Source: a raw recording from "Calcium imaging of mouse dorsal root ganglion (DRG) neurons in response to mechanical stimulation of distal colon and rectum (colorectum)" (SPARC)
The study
The authors image dorsal root ganglia (DRG) still connected to the colorectum ex vivo, apply mechanical and chemical stimuli to the gut, and ask which neurons respond and where they lie.

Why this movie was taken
It is one of many recordings made to survey ganglia from several spinal levels, and was not chosen for what it shows. It films the L6 DRG of a female mouse, 16.7 weeks, saline group. VGLUT2 sensory neurons express GCaMP6f (brighter when calcium rises); widefield. The stimulus, inferred from the file name, is probably graded colorectal distension (15 to 60 mmHg); onset times are not recorded. "lyr1" probably means one of several focal layers. Only a small share of the neurons serve the colon. Top: fluorescence as deposited, reduced in size. Bottom: same field, aligned, each spot's rise over baseline relative to its surroundings (black none, white 4%), lightly smoothed; it hides field-wide changes, and movement, focus shifts or debris can light it up. 175 frames, one in 12 of 2100 kept, about 0.2 s apart over about 35 s (timed from this mouse's other recordings); brief events can be missed. Scale not recorded.

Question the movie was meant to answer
Do any neurons in this ganglion change calcium during the recording, and if so which, when and for how long?

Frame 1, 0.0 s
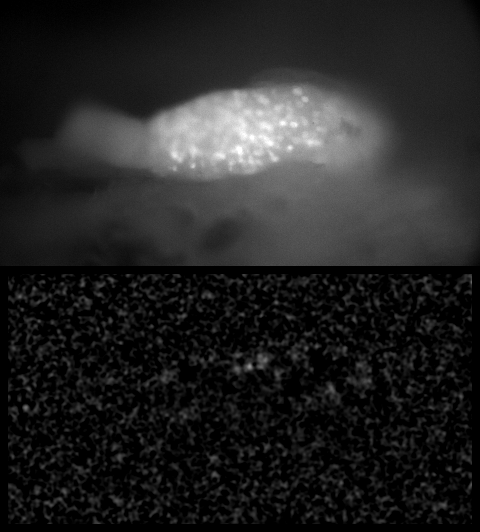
This L6 dorsal root ganglion holds the cell bodies of sensory neurons, each with one axon that splits toward the periphery and the spinal cord. A few of these neurons normally supply the colorectum. When the gut wall stretches, mechanically gated channels in their endings depolarise the membrane. If spikes form and reach the soma, voltage-gated calcium channels open there, and GCaMP6f should brighten within a fraction of a second. In this type of preparation it resolved single spikes up to 4 Hz [PMC6513768], so one spike's signal fades quickly and a burst's more slowly. The probable distension therefore tests which somata receive spikes from the gut.

At this moment the ganglion appears largely quiet. Many VGLUT2 somata stand out as small round bodies, most sharply along one flank, while others blur into a haze from deeper or out-of-focus cells. The paler, tapering nerve or root at one end shows no resolvable somata. Resting brightness does not identify active cells, because it also depends on GCaMP expression, depth and focus.

The rise map shows mostly noise, with a few weak patches along the ganglion's upper margin and toward its far end. These could be slight calcium elevations, but a small shift of the tissue edge would look similar, so no neuron can yet be called responsive.

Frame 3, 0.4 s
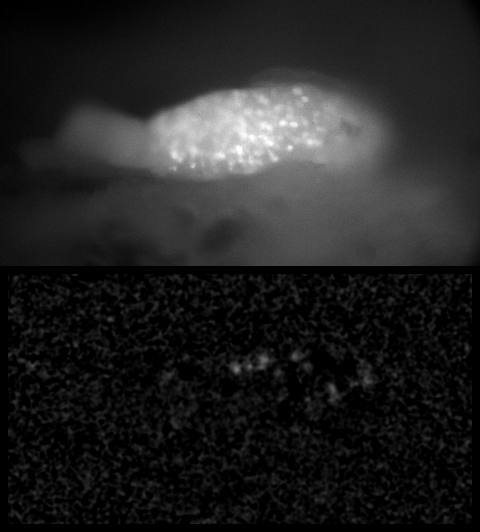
The ganglion still shows no clear spike-driven calcium response. No soma visibly brightens in the raw fluorescence, and the weak patches on the rise map stay in the same places. They stand out a little more now, partly because the noise around them has dropped. A faint additional patch has emerged farther along the upper margin, near a pair of distinct somata. It is the only candidate for a newly active cell, but it is too weak to call.

Their persistence argues against pure noise, yet does not establish firing. A burst should lift GCaMP6f in a discrete, soma-sized spot and then decay, whereas these patches mostly follow the ganglion's margin and far end, with regions of no relative rise beside them. That pattern probably reflects a slight tilt or focus change of the tissue. Slow calcium elevation in a few neurons, already under way when recording began, remains possible; a decay at fixed somata would favour it.

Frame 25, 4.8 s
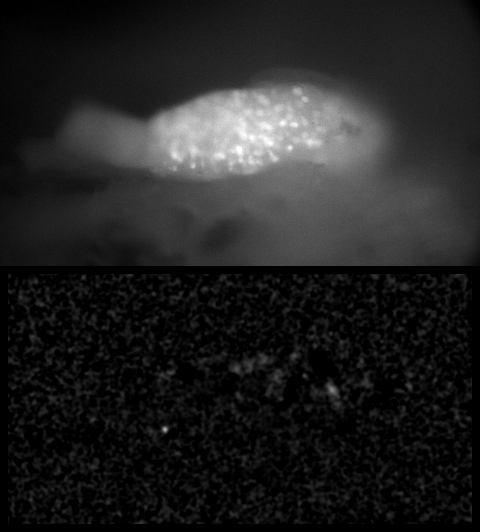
One neuron on the ganglion's lower flank, near the tapering nerve or root, is now the first good candidate for a calcium response. A compact, soma-sized spot is absent at 2.6 s, appears weakly at 3.4 s, is dimmer at 4.0 s and is clearest at 4.8 s, always in the same place, just beside the sharply focused small somata. Its neighbours stay dark and the ganglion as a whole does not shift over these seconds, so a tilt of the tissue would not readily explain it. Probably a few spikes reached this soma and opened its calcium channels, with renewed firing adding to the signal. In raw fluorescence the spot gains about 4% on its surroundings, too little to see by eye, so debris or very local movement is not excluded. Distension could be driving it, but without an onset time spontaneous firing is equally possible.

The upper-margin patches weaken but persist without any discrete soma emerging, and the earlier candidate there is no clearer. The elongated patch at the far end persists beside a dark mark, still more consistent with slight movement than firing.

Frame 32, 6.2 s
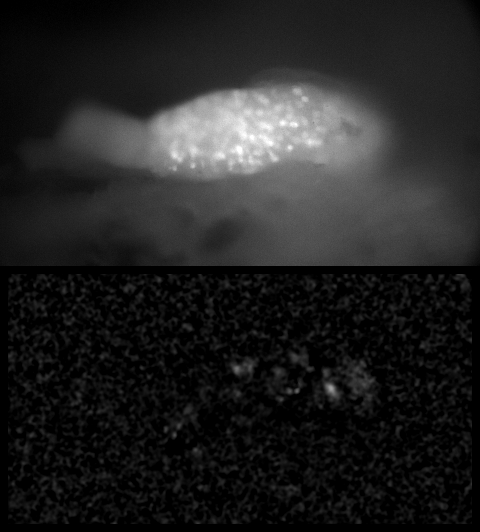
The calcium signal in the lower-flank neuron near the nerve or root has ended. Its soma-sized spot weakens through 5.0 and 5.2 s, is barely present at 5.6 s and is lost in noise by 5.8 s. A fade of about a second at one fixed spot fits a short burst: once spikes stop, calcium channels close, pumps and buffers clear calcium, and GCaMP6f releases it. This strengthens the case for brief firing without proving it or linking it to distension.

The whole ganglion then changes position or focus slightly, within about 0.4 s around 5.8 s, after several steady seconds. The far-end patch beside the dark mark brightens, and a broad haze appears beyond it where few somata resolve. By 6.2 s small specks also appear among the sharply focused mid-ganglion somata and near the former spot. Such scattered, partly elongated changes probably reflect that shift, though weak firing in a few cells is possible. A first pressure step in the gut could tug the ganglion through its nerve like this, but that is a guess. The upper-margin patches persist.

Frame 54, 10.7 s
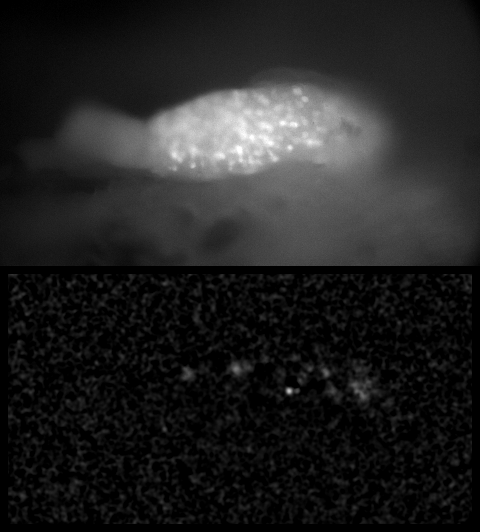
A second candidate is raised in the sharply focused mid-ganglion group, either firing or displaced. Its soma-sized spot is lost in noise at 8.4 s, returns weakly at 9.3 s, and is bright at 9.9 and 10.7 s, so any calcium rose within about 1.5 s and has stayed up. Repeated spikes could hold it there, because GCaMP6f would otherwise be fading. A touching neighbour behaves differently: it rose with the ganglion's shift near 6 s, was the stronger of the two at 7.0 to 8.4 s and is dimmer now. Such independent timing leaves room for real activity. Yet the two spots lie at either end of one elongated bright body, which could be one soma or two touching ones, and its middle rises much less. Slight displacement or defocus of a bright cell would also light its ends.

Near the first candidate on the lower flank, small specks flicker at 9.9 s and are faint by 10.7 s, too weak to call renewed firing. The far-end patch beside the dark mark fades after 9.3 s, while the broad haze and upper-margin patches persist, as diffuse focus change would produce. Distension remains an unproven cause.

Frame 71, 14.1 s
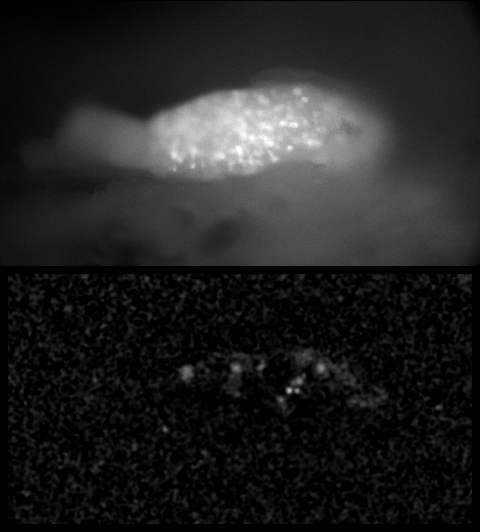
The mid-ganglion pair now looks less like steadily firing neurons and more like somata carried slightly in and out of focus, although intermittent firing is still possible. The ganglion slips back near 10.8 s and shifts again at about 12.1 s, and the pair follows. The brighter spot is strong at 11.3 s, lost by 11.9 s and back at 12.5 s. Its touching neighbour is already lost at 11.3 s, returns with it and matches it by 12.9 to 13.5 s. Calcium clearance and a fresh burst could do this, but the diffuse patches toward the far upper margin also weaken and return over the same interval. By 14.1 s more spots line up beside the pair and the margin patches form an arc, as small tissue motion would produce.

The first displacement lasted about 5 s. Published distension in this type of preparation used 5 s pressure steps [PMC6513768], so each shift may mark a step tugging the tissue; a shared spike volley could then coincide with it. This is still a guess.

At the first candidate on the lower flank, a weak spot peaks at 11.3 s, fades, and recurs by 13.5 s. The 11.3 s rise falls while the tissue is back, so brief repeated firing there remains possible. No soma clearly brightens to the eye in raw fluorescence.

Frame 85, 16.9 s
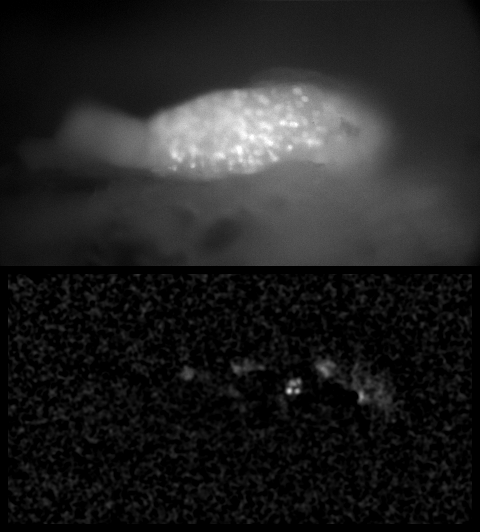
The mid-ganglion pair now holds its signal for the whole interval, as two neighbouring somata would if repeated spikes kept reloading them with calcium faster than pumps could clear it. One of the two peaks at 15.9 to 16.5 s and then evens out with its partner, while the spots beside them draw into a compact cluster of about four. The ganglion, however, also holds its shifted position from about 12.3 to 16.9 s, so a steady signal does not separate firing from a small lasting focus shift. Several adjoining bright spots rising together by a few percent fit either reading.

One of the cluster behaves less like the shared shift. A spot just above the pair, weak at 13.3 s, climbs gradually to about 3 to 4% above its early level by 16.9 s although the field is steady. Slowly accumulating calcium under repeated spikes could do this, as could slow drift.

The first candidate on the lower flank fades into noise without a new burst. By 16.9 s the far-end haze is strong beside a widening dark band, and the upper-margin patch nearest it is broader than one soma. Both probably reflect movement. The pair's rise at 12.5 s coincided with a field-wide shift, so a stimulus could have caused both, but this is unproven.

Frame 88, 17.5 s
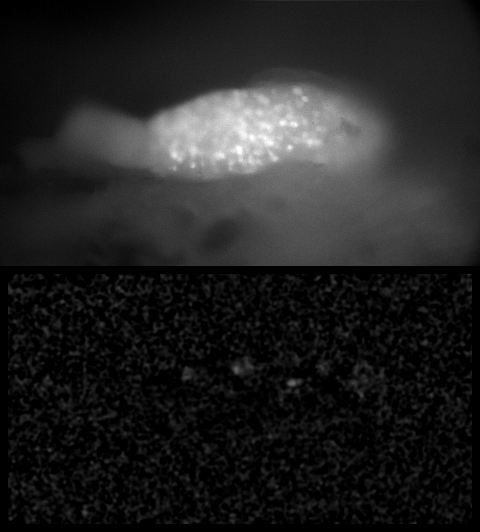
The mid-ganglion cluster is losing its signal in step with the far end of the ganglion, so the tissue has probably slipped back in position or focus rather than several neurons ending their firing together. The lower two spots are bright at 16.9 s, dim steadily and are lost in noise by 17.5 s, while one of the spots above them persists weakly. Over the same 0.6 s the far-end haze and the nearest upper-margin patch fade too, and the dark area between them and the cluster shrinks. The displacement that ends here lasted about 5 s, like the one that ended near 10.8 s. Such regular holds suggest an imposed stimulus, plausibly the pressure steps, rather than random drift.

Calcium clearance after a burst could roughly match this speed, and the uneven fade within the cluster leaves some room for real activity, but it would not explain the diffuse haze. Another upper-margin patch stays and becomes rounder, though still broader than one soma. The first candidate on the lower flank remains silent.

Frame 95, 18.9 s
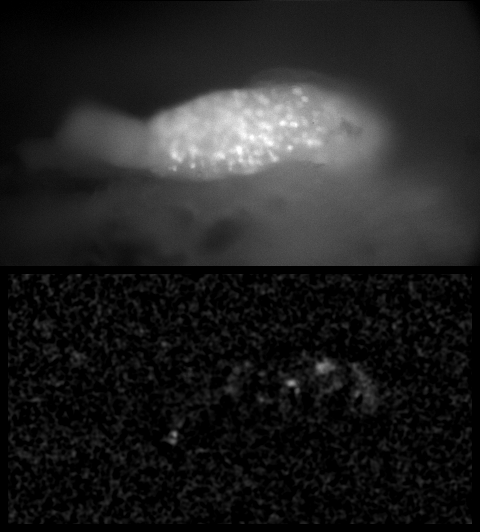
The ganglion shifts away and back over this interval, because signals in unrelated places fall and return together. The mid-ganglion spots and far-end haze fade until little stands out at 18.5 s. By 18.7 to 18.9 s, one mid-ganglion soma, a broad upper-margin patch, an arc following the ganglion's far edge and two or three spots on the lower flank near the nerve or root all rise at once. Firing cannot explain an arc along an edge where few somata resolve.

This is the third such shift, after those near 5.8 and 12.1 s. The spacing of about 6.5 s would suit 5 s pressure steps separated by short rests. A distension step could tug the ganglion through its nerve and, at the same time, send a spike volley that loads colon-supplying somata with calcium, so coincidence with the shift does not by itself argue against firing.

The clearest new flank spot lies close to the ganglion's lower edge, separate from the first candidate, which stays dark. It showed nothing at the two earlier shifts and now gains about 4% on its surroundings in raw fluorescence by 18.9 s. That selectivity makes it a possible afferent recruited by a stronger stretch. A fainter spot beside it already flickered at 17.9 s.

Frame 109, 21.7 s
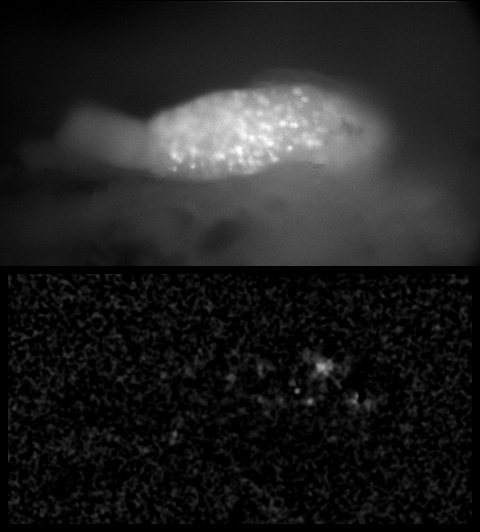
One mid-ganglion soma now behaves most like a neuron firing a short burst. Its signal peaks at 19.3 s, falls by 19.9 s and is almost lost by 20.7 s, a time course that spikes followed by calcium clearance and GCaMP6f decay would give. The ganglion meanwhile stays in its shifted position, so this fade is not simply the tissue moving back. Its small neighbour below outlasts it, staying weakly lit to 21.7 s along with the held shift, though slight tilt can still move adjoining somata through focus at different times.

The new lower-flank soma near the ganglion's edge drops from its peak by 19.3 s but stays about 2% above its surroundings to 21.7 s. A brief volley at the onset followed by sparse firing would look like this.

The upper-margin patch hardly changes, and keeps a brighter centre within a diffuse halo. A deeper neuron held at raised calcium by repeated spikes could look like this through scattering tissue, but so could the lasting focus change that came with the shift. Motion clearly contributes at the far end, where the arc breaks up and by 21.7 s bright rims flank a sharp dark spot. Both soma rises began with the shift at 18.7 s, which would fit a distension step, although its timing is inferred only from the tissue.

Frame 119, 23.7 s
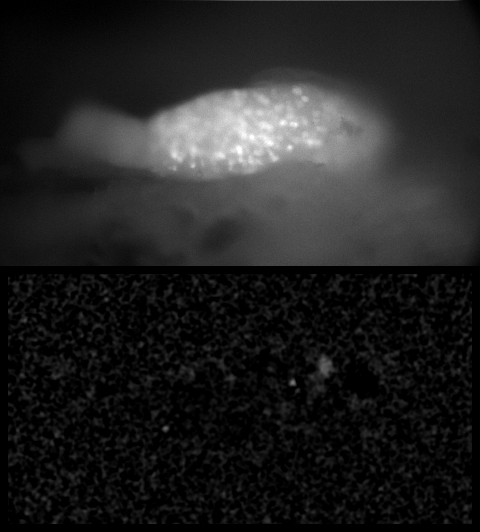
Three adjoining mid-ganglion spots are lit together, so either shared spike input reloaded them with calcium or the tissue holds them in focus; the evidence is mixed. By 22.1 s the upper soma that had nearly faded is back, its lower neighbour persists and a third joins. All three hold through 23.1 s, which repeated firing could sustain. The third then drops almost to noise by 23.3 s, the lower neighbour fades, and by 23.7 s mainly the upper one remains. GCaMP6f in DRG somata can fall this fast, but the ganglion also starts to slip back at about 23.4 s, ending a hold of nearly 5 s, and the broader patches weaken with it.

The lower-flank soma near the ganglion's edge grows again to about 4 to 5% above its surroundings by 23.1 s, before the tissue slips, as renewed firing late in a held stretch could cause. It weakens by 23.3 s and is gone by 23.7 s. The compact spot then visible slightly nearer the nerve matches the first candidate of the early recording, so two separate lower-flank neurons are in play. The second appears as the tissue returns, so firing and displacement both remain possible. The diffuse upper-margin patch persists but dims. The timing suits a distension step that started at 18.7 s and ended here, but does not prove it.

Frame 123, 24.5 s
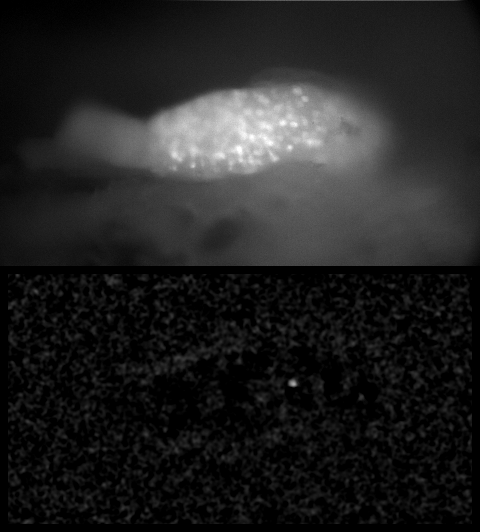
The upper mid-ganglion soma now separates from the rest of the ganglion, as a neuron would if continued spikes kept calcium entering while nothing comparable happened around it. Its compact spot persists from 23.7 s and strengthens modestly to 24.5 s, although the ganglion has slipped back and the diffuse upper-margin patch disappears by about 24.3 s. The first lower-flank candidate, nearer the nerve, fades almost into noise. A single shared change no longer accounts easily for all three.

The ganglion is still moving, though. Areas of no relative rise spread through it, and a faint band forms along its upper margin by 24.5 s. A dark area directly below the soma, where its lower neighbour had been lit, could mean displacement, and falling surroundings would exaggerate a relative rise. The margin patch's loss with the shift weakens the idea of a deep, repeatedly firing neuron. If the tissue's return marks the end of a pressure step, this soma's rise outlasts the stretch, so distension is not a simple cause of it.

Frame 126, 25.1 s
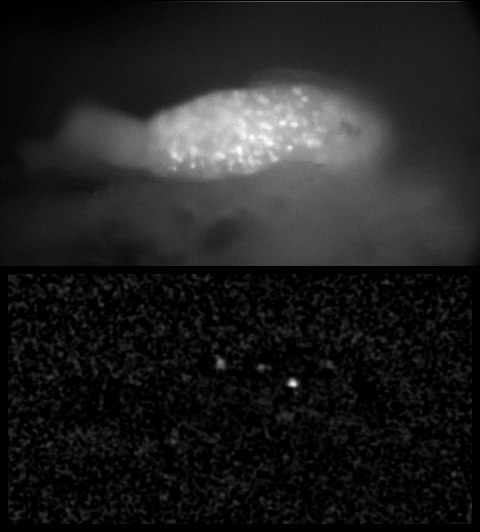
The upper mid-ganglion soma still behaves like a neuron whose calcium is held up by repeated spikes, because its signal strengthens gradually from 24.5 to 25.1 s instead of decaying. Over the same interval the faint band along the upper margin disappears, and the areas of no relative rise shrink, including the one below this soma. Its rise is therefore less likely to be only a product of falling surroundings. In raw fluorescence it climbs from about 4 to 6% above its surroundings, relative to the start of the recording, a change too small to see by eye.

Two weaker spots emerge between this soma and the upper margin on the nerve side from 24.7 s and become clear by 24.9 s, and a third, very faint one appears toward the far end at 25.1 s. The one nearest the nerve is new: its place had stayed flat for most of the recording. A few neurons could be starting to fire together, as a shared gut stimulus might cause. But these spots emerge as the wider pattern begins to reverse, so the ganglion settling back into focus is also possible. Distension remains unproven.

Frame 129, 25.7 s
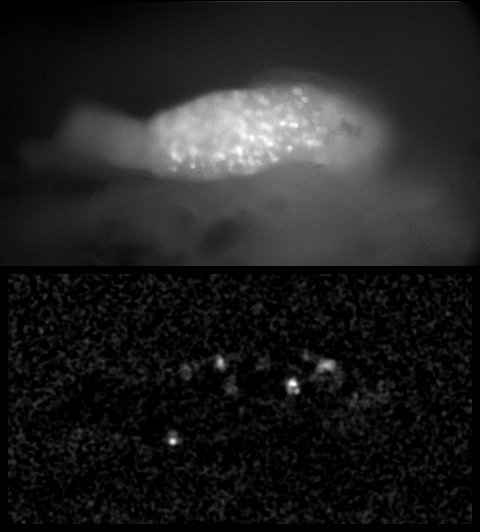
A lower-flank soma at the ganglion's edge near the nerve now gives the sharpest rise of the recording, most likely a spike volley opening its calcium channels. Between 25.1 and 25.3 s it gains about 7% on its surroundings in raw fluorescence and peaks near 8% at 25.7 s. In this type of preparation a 3% rise within 0.2 s was counted as a transient [PMC6513768]. The spot is a compact disc without a dark counterpart, the nearest sharp soma hardly changes, and other places along the same edge show no such jump. It is the soma that rose at 18.9 s.

The ganglion shifts as a whole at the same moment, for the fourth time at about 6.5 s intervals: the far upper-margin patch swells, haze gathers beyond it and a neighbour below the upper mid-ganglion soma reappears. A distension step would explain both a tug on the tissue and a volley in one afferent, whereas motion alone explains the haze but poorly explains the edge soma.

The upper-margin spot nearest the nerve also brightens, to about 5% in raw fluorescence, and the upper mid-ganglion soma stays high without decay. Because these changed with the shift or before it, firing there is less certain.

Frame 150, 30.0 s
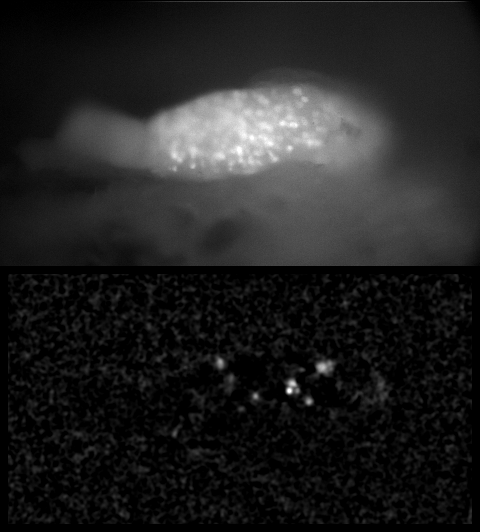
The lower-flank soma at the ganglion's edge completes the clearest burst-like time course in this recording. After its abrupt rise at 25.1 to 25.3 s its raw signal is about 8% up at 25.7 s, half of that by about 26.6 s and near baseline by 28 s, as calcium clearance and GCaMP6f decay would produce once spiking slowed. The ganglion holds its shifted position until about 30.0 s, so the fade is not the tissue moving back. A volley at the start of a stretch that then adapts would look like this.

Two small spots flanking the mid-ganglion group become clear by 27.2 s. The one toward the nerve rises by 2 to 3% within about 0.4 s near 26.9 s, well after the shift, and holds, so a delayed neuron is possible; the other grows gradually. The upper mid-ganglion soma dims only slightly while a lower neighbour becomes the brightest, and the upper-margin spot nearest the nerve stays raised. Repeated firing with shifting strength could sustain these, but so could a stable new focus, since the far margin patch and haze also persist and dark areas border the group. Distension is the likely cause for the edge soma, although the stimulus itself was not recorded.

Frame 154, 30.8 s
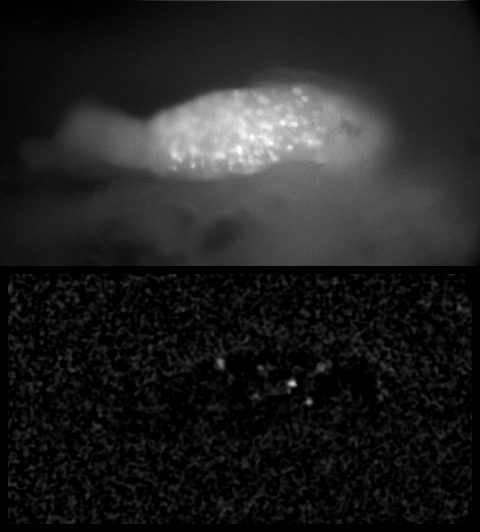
Most of the ganglion's raised signals fall together as the tissue slips out of the position or focus it held to 30.0 s, while a few spots resist the change. The hold lasted about 5 s, like the earlier ones, so this may be the release of a fourth pressure step. The far-end haze is largely gone by 30.4 s, with a dark area spreading in its place, and the far upper-margin patch fades steadily to 30.8 s. The lower mid-ganglion spot, the brightest at 30.0 s, falls almost to noise over the same 0.8 s, and the flanking spot nearer the nerve fades too. The end of firing with calcium clearance could dim single somata at about this speed, and would also follow release of a stretch, but not the haze.

The upper mid-ganglion soma stays bright, the upper-margin spot nearest the nerve keeps most of its rise, and the flanking spot toward the far end dims only modestly. In raw fluorescence the upper soma stays 5 to 6% above its early level, so its rise is not just exaggerated by falling surroundings. Continued spiking could hold its calcium up, but an afferent driven by the stretch alone should quieten now, so ongoing activity or slow drift fits it better.

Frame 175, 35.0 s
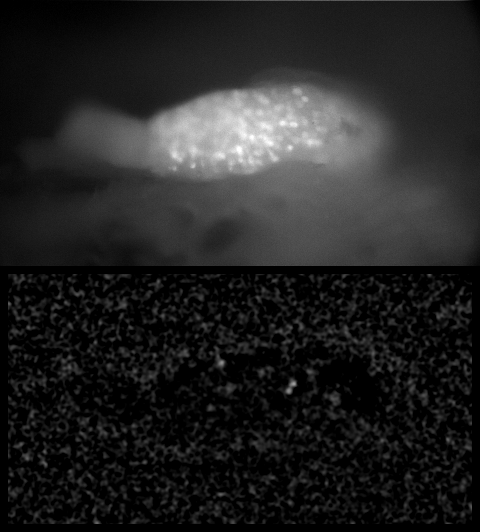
The upper mid-ganglion soma keeps its signal up until 34.2 s, as continued spiking could do by reloading calcium faster than the cell clears it, then dims by 35.0 s. The flanking spot toward the far end fades out between about 32 and 33.6 s and a diffuse patch grows farther along beside a lasting dark area, so the soma does not simply follow the tissue around it. The upper-margin spot nearest the nerve also stays raised by about 3 to 4% to the end.

The upper soma's touching lower neighbour flickers at 33.0 s, nearly vanishes, and matches it at 35.0 s. Spikes could fade in one cell as they begin in the other, but a small displacement would also pass signal between adjoining somata, and the noise is higher at 35.0 s.

No further field-wide shift like the earlier four occurs, and the lower-flank edge soma stays silent. By the end, that edge soma is the best candidate responder: quiet at the first two shifts, moderate at the third, strong and rapidly adapting at the fourth. The upper soma has been raised almost continuously since about 22 s, through rest and shift alike, which firing or lasting focus drift could equally explain. Stimulus times were not recorded, so the link to distension is probable, not proven.

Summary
This L6 ganglion holds the cell bodies of sensory neurons, a few of which normally supply the colorectum. Spikes that reach a soma open voltage-gated calcium channels, and GCaMP6f brightens; in this type of preparation it follows single spikes up to 4 Hz [PMC6513768]. Most VGLUT2 somata here showed no clear rise. The ganglion shifted slightly as a whole four times, from about 5.8 to 10.8, 12.1 to 17.0, 18.7 to 23.5 and 25.1 to 30.1 s. Two other recordings of this ganglion with the same probable distension also show four such holds; one with mucosal shear does not. They probably mark published-style 5 s pressure steps tugging the tissue. A soma at the lower-flank edge near the nerve rose about 4% at the third shift and 8% at the fourth. A separate lower-flank neuron gave a possible burst at 3.4 to 5.6 s, before any shift. A mid-ganglion soma peaked at 19.3 s and stayed raised from about 22 to 35 s. Two spots below it, the far margin patch and the haze largely came and went with the shifts.

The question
Yes, probably for one neuron. The lower-flank edge soma rose by about 7% within 0.2 s at 25.1 to 25.3 s, halved by about 26.6 s and was near baseline by 28 s while the tissue stayed shifted, so motion alone does not explain it. It also rose at 18.7 to 18.9 s, stayed up by 2 to 5% to 23.3 s, and was silent at the first two shifts. In another distension recording of this ganglion, at a different focal layer, a spot at the same place rises 5 to 6% at the second, third and fourth shifts; under shear it shows no comparable response. Distension is therefore the likely cause, though step times are inferred from tissue movement. The upper mid-ganglion soma is a weaker candidate: about 6% up, but it outlasts the fourth shift. The first lower-flank neuron fired possibly, not with the shifts. The remaining spots cannot be separated from movement, and field-wide calcium changes would be hidden.

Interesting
1. The edge soma ignored the first shift in both recordings and answered later ones with a volley that decayed within 2 to 3 s. If the steps rise from 15 to 60 mmHg, this resembles a high-threshold muscular afferent, a class that responds from 30 mmHg and clusters caudally in L6 [PMC6513768]. Confidence is moderate; full-rate traces aligned to recorded pressure would test threshold and adaptation.

2. The upper mid-ganglion soma's plateau lasts through both shift and rest. This could reflect ongoing firing, after-discharge following stretch, or slow focus drift. Confidence is low; a calcium-insensitive reference dye and longer recording after the last step would separate these.

3. A spot on the upper margin toward the nerve was flat until about 24 s, rose by about 5% around the fourth shift and stayed up to 35.0 s, so it is one lasting change rather than a spot that came back. It could be a neuron recruited late or a tissue edge that did not return. Confidence is low; confocal imaging at that depth and retrograde colon labelling would show whether a colonic soma lies there.

